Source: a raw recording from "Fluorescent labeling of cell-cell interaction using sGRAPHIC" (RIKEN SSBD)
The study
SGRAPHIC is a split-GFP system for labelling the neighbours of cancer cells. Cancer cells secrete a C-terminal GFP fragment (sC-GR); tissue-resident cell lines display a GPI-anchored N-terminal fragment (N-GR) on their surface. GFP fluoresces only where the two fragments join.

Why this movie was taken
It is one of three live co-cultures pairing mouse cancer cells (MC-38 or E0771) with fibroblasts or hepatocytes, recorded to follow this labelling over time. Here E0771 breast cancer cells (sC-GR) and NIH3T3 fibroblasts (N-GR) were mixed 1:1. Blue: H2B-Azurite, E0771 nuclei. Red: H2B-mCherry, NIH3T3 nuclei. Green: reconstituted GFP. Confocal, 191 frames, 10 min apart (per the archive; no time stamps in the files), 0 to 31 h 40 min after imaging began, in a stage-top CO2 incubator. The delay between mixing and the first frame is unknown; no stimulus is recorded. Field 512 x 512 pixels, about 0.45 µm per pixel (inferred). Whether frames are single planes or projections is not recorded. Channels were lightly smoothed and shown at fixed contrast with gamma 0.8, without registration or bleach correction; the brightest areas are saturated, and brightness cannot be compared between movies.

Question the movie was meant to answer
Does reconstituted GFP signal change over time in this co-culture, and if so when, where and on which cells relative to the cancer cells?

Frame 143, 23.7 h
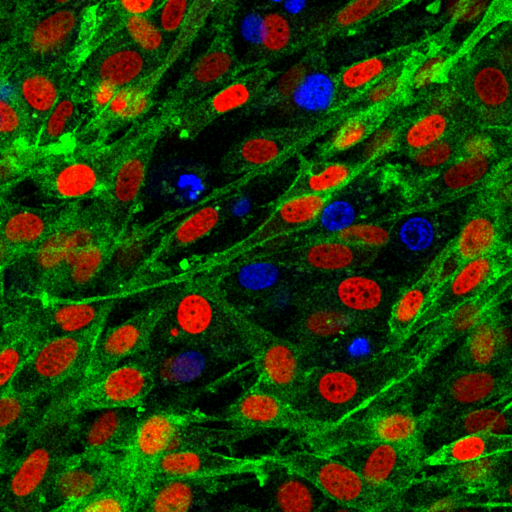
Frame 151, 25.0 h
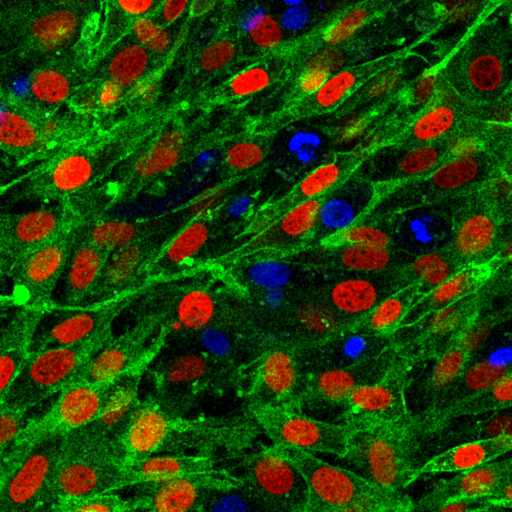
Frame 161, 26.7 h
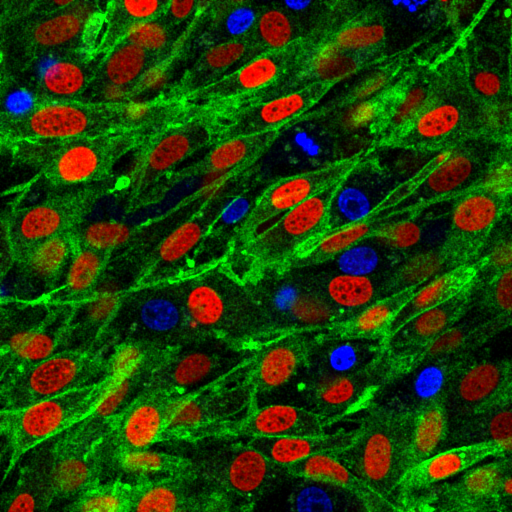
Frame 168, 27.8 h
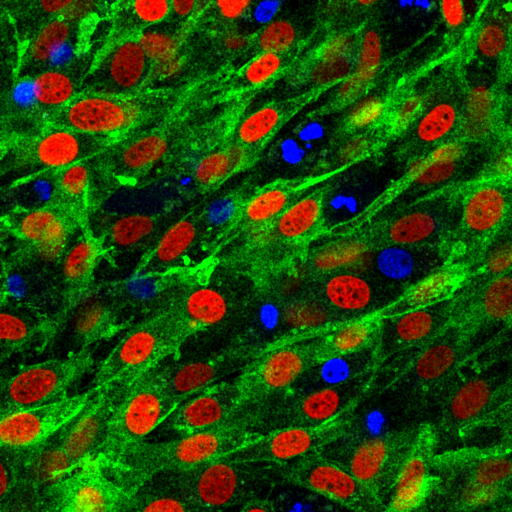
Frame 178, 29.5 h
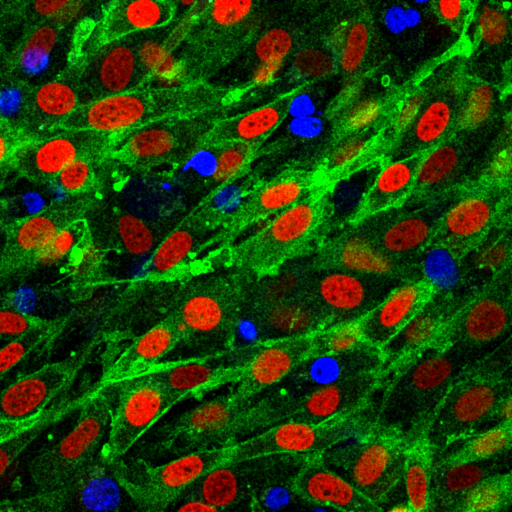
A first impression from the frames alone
Cancer cell condenses its chromatin, shows no anaphase, and apparently leaves a round, granular, Azurite-hazy body for about nine hours. Seen: the large nucleus clumps by 22.8 h and is still unsegregated at 24.3 h. From 25 h the chromatin is gone from view, and a dark, hazy, granule-filled body stays in the same gap, elongating and later rounding, to 31.7 h. Neighbouring fibroblast membrane frames it but does not refill the gap. Inference: prolonged arrest, slippage with chromatin out of plane, or a non-lysed dead cell. H2B-Azurite dispersed in the cytoplasm would explain the haze. An uncleared cancer-cell corpse or arrested cell would also hold a GFP-poor hole open in the label map.

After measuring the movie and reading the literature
A failed division leaves a seemingly nucleus-free cell body
One large mouse breast cancer cell stalls in division for at least two hours, its DNA slides out of the imaged layer, and its cell body stays in view for almost seven hours, changing shape and later seen joined by a thin DNA thread to a compact nucleus beside it; whether the two parts really separated could not be tested.

What is untested comes first. E0771 cells have no membrane marker here and no z-stack is available, so nothing can show whether the body and the nucleus described below are two compartments or one cell. Everything concerns one cell.

A large cancer cell near the centre enters mitosis and loses its nuclear boundary by frame 138, 22.8 h. Its chromatin stays condensed and unsegregated for at least 2 h, shifting to one end as the cell stretches between fibroblasts. At frame 151 the chromatin leaves the imaged depth. The body, outlined by dim dispersed H2B-Azurite, is followed without a break to the last frame, stretching, bending and finally rounding. So far the first reader was right.

The reader missed the return of chromatin: a blurred glow over the body at frame 165, a bead from 166, then a compact nucleus beside it joined to the bead by a thread. The thread outshone all 60 random paths at seven frames between 172 and 188, but not at 184-187, and could not be told from background at 190-191. The chromatin had mostly moved out of plane, and anaphase cannot be ruled out in the blind interval.

The body's haze stays at or above its mitotic level (6.7-6.9, then 7.0-9.4). The nucleus has background-level haze on its far side in 6 of 6 frames. Both favour a body cut off from the main chromatin. Against that, cytoplasm flanks the thread at frames 177-180, the neighbour's haze fell only from 5.8 to 4.2 after division and returned to 5.0, ordinary nuclei can also lack a haze ring, and rounding thickens the body. A lopsided, incomplete or complete cleavage (about 40%) is barely ahead of one intact cell with its nucleus at the end of a narrow neck.

The imaging matters. The paper projects a chosen part of the stack. That can hide a nucleus, and can lay a bead over a body it is not in. It is unlikely to make a thread that persists between two moving objects, or a continuous body. Smoothing and saturation prevent DNA measurement.

Of three traced E0771 mitoses with a visible outcome, two gave two nuclei. Late mitoses were slow, cause untested. No equivalent was found in the one other movie, and no passage read in the source paper mentions it. The nearest opened work, confined HeLa divisions (PMC3382600), shows delay and unequal daughters; the tethered, seemingly nucleus-free body is what remains as new, as a single unproven case.

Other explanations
1. Mitotic slippage in one intact cell whose nucleus sits in another plane or is squeezed at the end of a narrow neck (about 35-40%, nearly equal to the leading reading). For: the haze flanking the thread at frames 177-180, nuclei going in and out of focus throughout, and a nuclear tail that may be a squeezed nucleus. Against: body haze does not fall after the nucleus looks smooth, though haze is a weak marker.
2. Dying cell or corpse (about 15%). For: rounding, small edge bumps from about frame 179, rising haze, compact saturated nucleus. Against: hours of elongating, bending and re-rounding, no chromatin fragmentation, outline kept. Late death after failed division fits the leading reading too. No viability marker exists.
3. The late nucleus belongs to another E0771 cell (about 5-10%). For: about 2.2 h with no in-focus chromatin. Against: the thread, and the glow first appearing over the body.
4. The late body is a different cell: excluded by continuous overlap.
Percentages are judgement.

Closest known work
Nearest opened: PMC3382600 (passages). HeLa cells confined in height show delayed mitosis, unequal daughters and death. Same: slow, lopsided division of a squeezed cancer cell. Left as new here: a body without its main chromatin, followed for hours with a DNA tether; in the passages read that paper does not report one.
PMC2525683 (opened, passages): Drosophila S2 cells lacking topoisomerase II show bridges, and sister centromeres moving to the same pole. Same: bridge, failed separation. Differs: fly cells, induced loss.
PMC10620154 (opened, passages): strong imaging light lengthens mitosis in RPE1 cells (19.8 to 28.8 min). Same: possible cause of delay. Differs: much smaller delay.
PMC6721694 (opened, passages): cites chromatin bridges and furrow regression giving binucleate cells. Differs: the parts re-fuse.
PMC12940321, PMC3411112 (abstracts only): chromatin bridges delay final separation of daughters. Differs: two nuclei.
PMC7500557 (abstract only): artificially enucleated cells keep some properties. Differs: induced enucleation.

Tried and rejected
Total chromatin before and after: rejected, pixels saturate. Body mask at frames 181-187: merges with the nucleus, so a check used separate regions. First thread controls: near ones snapped to the nucleus and two distant ones hit objects; replaced by 60 random paths, which weakened the thread at 184-187. Earlier neighbour haze fall of 7.4 to about 3 (ring percentile): ring metric mixes cell and background, and the same ring rose again to 4.5 at frame 180; replaced by the common metric, where the fall is modest. That metric keeps only pixels above a floor, so it overstates dim cells. Repeats: cells lost from focus near frames 158 and 176 only faded, no outcome. Haze-body search in MC-38: no match. Not tested: whether the body causes the GFP-poor gap.

